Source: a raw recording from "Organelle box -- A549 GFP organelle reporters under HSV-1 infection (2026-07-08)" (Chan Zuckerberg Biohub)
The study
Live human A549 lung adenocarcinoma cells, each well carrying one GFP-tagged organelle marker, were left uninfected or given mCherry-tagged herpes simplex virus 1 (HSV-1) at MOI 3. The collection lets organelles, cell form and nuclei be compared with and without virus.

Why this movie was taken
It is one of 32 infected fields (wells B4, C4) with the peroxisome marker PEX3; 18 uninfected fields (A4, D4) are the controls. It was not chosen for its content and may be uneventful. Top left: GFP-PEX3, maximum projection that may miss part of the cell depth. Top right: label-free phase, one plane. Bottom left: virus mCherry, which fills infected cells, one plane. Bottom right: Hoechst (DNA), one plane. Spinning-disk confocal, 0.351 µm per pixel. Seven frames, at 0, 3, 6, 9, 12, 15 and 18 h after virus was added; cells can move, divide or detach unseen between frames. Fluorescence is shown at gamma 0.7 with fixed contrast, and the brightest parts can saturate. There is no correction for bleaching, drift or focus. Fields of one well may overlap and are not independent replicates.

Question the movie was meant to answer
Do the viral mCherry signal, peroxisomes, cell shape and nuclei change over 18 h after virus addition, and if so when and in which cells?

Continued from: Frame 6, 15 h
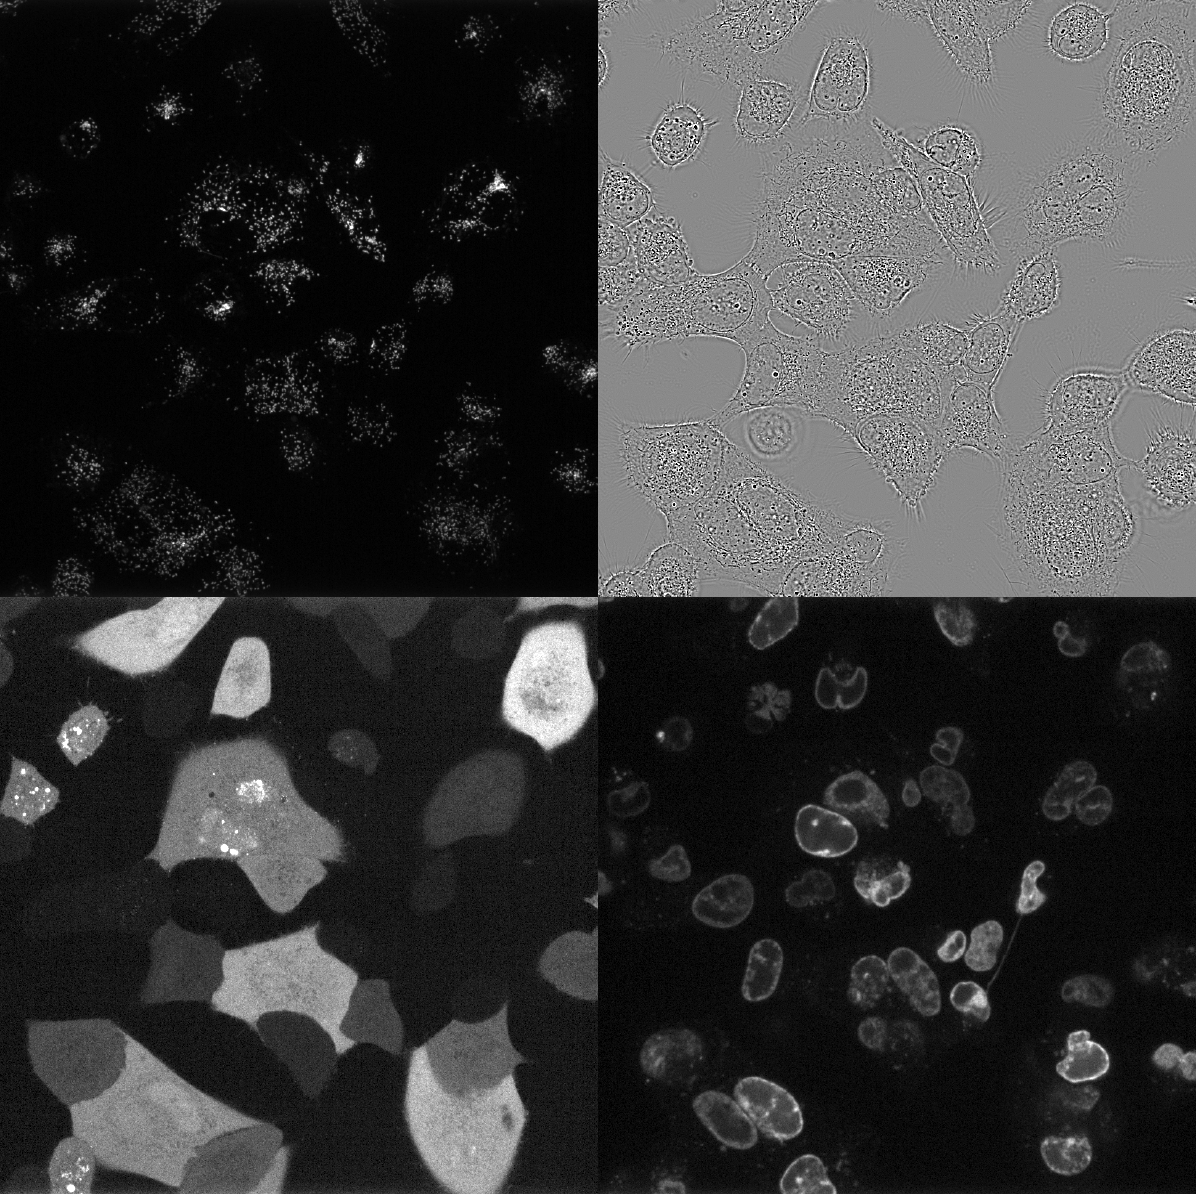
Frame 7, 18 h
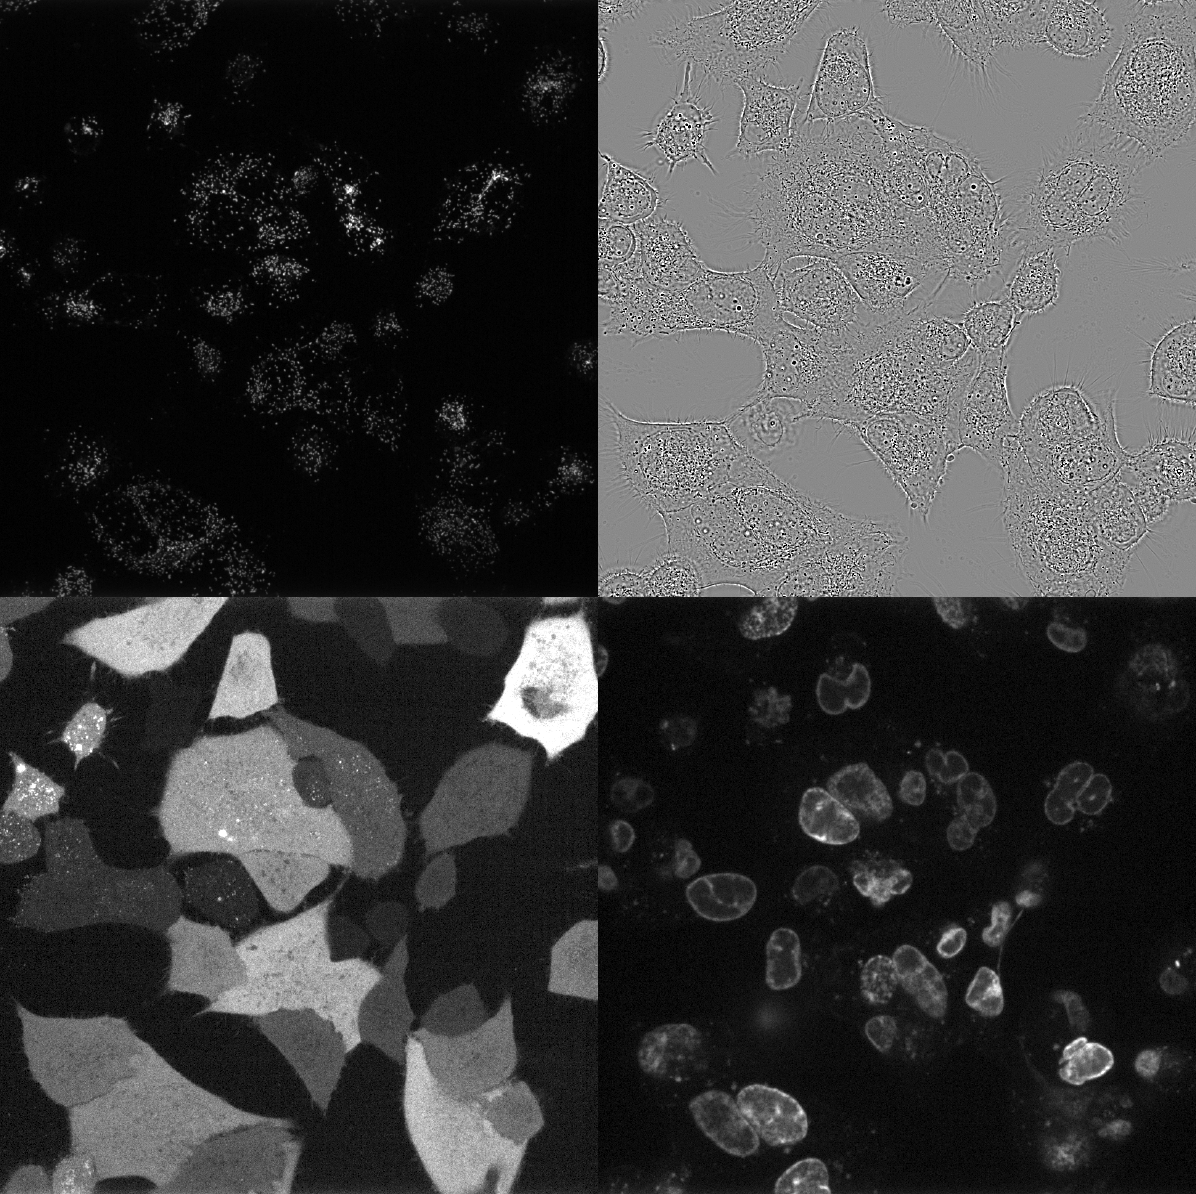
By 18 h nearly every cell still attached is expressing mCherry; cells left of and below the broad territory, at best barely detectable at 15 h, are now clearly if faintly positive. Expression stays staggered: the upper-right cell saturates, while the cell with the flower-shaped nucleus is barely lit, so lobing still does not track reporter.

The most informative event is beside that territory. A dim, dotted small cell and its mCherry-dark spindle neighbour have been replaced by one crescent with even reporter and scattered dots, apparently enclosing both sets of lobed nuclei. Local fusion is plausible, though independent expression and overlap remain possible; sharp steps persist around it.

The territory's large nuclear mCherry patches have mostly given way to a weaker nuclear glow and a few dots. The DNA-poor hole that one patch filled is also less distinct, so a shift in plane is as likely as dispersal. Many nuclei keep rim-and-clump chromatin. The chromatin bridge is still continuous, about 22 µm long, and has not snapped despite infection of both cells.

Peroxisomes have loosened in the round cell below the territory, yet remain clustered in the now-positive crescent, so dispersal does not simply follow reporter. Detectable puncta have not risen: they stand about a third below the start and total PEX3 signal at about 40%, whereas uninfected fields hold their signal and gain puncta. Several cells have spread locally, but cell-free area is still about a quarter of the field.

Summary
HSV-1 delivers its genome to the nucleus, where viral genes are expressed and DNA is replicated. Here the mCherry reporter lagged behind virus addition and rose cell by cell. At 0 and 3 h no cell showed it. By 6 h only a faint haze appeared, in at least two cells, while A549 cells had begun to contract. At 9 h several cells were clearly positive, and by 18 h nearly all attached cells were, at very different levels, probably reflecting dose, timing and possibly secondary spread. The main retraction came between 6 and 9 h, when cell-free area rose from about 5% to 20%, then levelled near 25%. From 9 h chromatin in several nuclei withdrew to the rim and a few clumps, becoming common by 15 h, probably because viral replication compartments expand (PMC6832731). Peroxisomes stayed punctate, moving between juxtanuclear clusters, rings and scattered arrangements, while total PEX3 signal fell to about 40%. Some cells re-spread by 15–18 h, and most sharp reporter boundaries show neighbours remaining separate.

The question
Largely answered for timing, partly for cause. Reporter is absent at 0–3 h, hinted at 6 h, definite in some cells at 9 h and nearly universal by 18 h. Chromatin changes at 9–18 h accompany infection, sometimes in dim cells, but nuclear lobing predates expression. Contraction is strongest at 6–9 h and also affects dark cells, which may be infected. Three uninfected fields instead closed their gaps, and the two with nuclear counts gained nuclei, while two other infected fields retracted, so virus treatment probably causes it. Peroxisomes redistribute in some cells without consistently following mCherry, and detectable puncta fell by about a third rather than rising. PEX3 signal held near its start in uninfected fields, so bleaching alone does not explain the loss; host shutoff (PMC7925104), peroxisome turnover, cell loss and crowding of puncta remain possible. Hoechst also dims in uninfected fields, so its fading is not viral. Few fields and wells were compared, and cells were not tracked individually throughout.

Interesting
1. *Local fusion.* A broad territory with at least two large nuclei appears by 12 h, including a neighbour that was mCherry-dark at 9 h, and an evenly filled crescent by 18 h, although a small cell at their border keeps its own reporter level. Moderate to low confidence in fusion. Test with faster imaging, a membrane dye, mixed differently labelled cells and a glycoprotein B-null virus.

2. *Nuclear mCherry patches.* In the territory, dots seen at 12 h become bright patches inside two nuclei by 15 h, one filling the DNA-poor interior, and weaken by 18 h; small cells carry cytoplasmic dots too. The nuclear position is clear in this plane; that they mark replication compartments is a guess, and their loss may be a change of plane. Test with ICP8 staining, LAMP1 labelling for the cytoplasmic dots, and z-stacks.

3. *Persistent chromatin bridge.* A DNA strand links two nuclei from 0 h, as a short neck, to 18 h, as a continuous strand over 20 µm long, although one nucleus shows clear rim-and-clump chromatin at 15 h. A bridge from faulty division before infection is likely; whether it carries viral DNA or proteins between nuclei is speculative. Test with lamin and BAF labelling, ICP8 staining and viral DNA FISH.

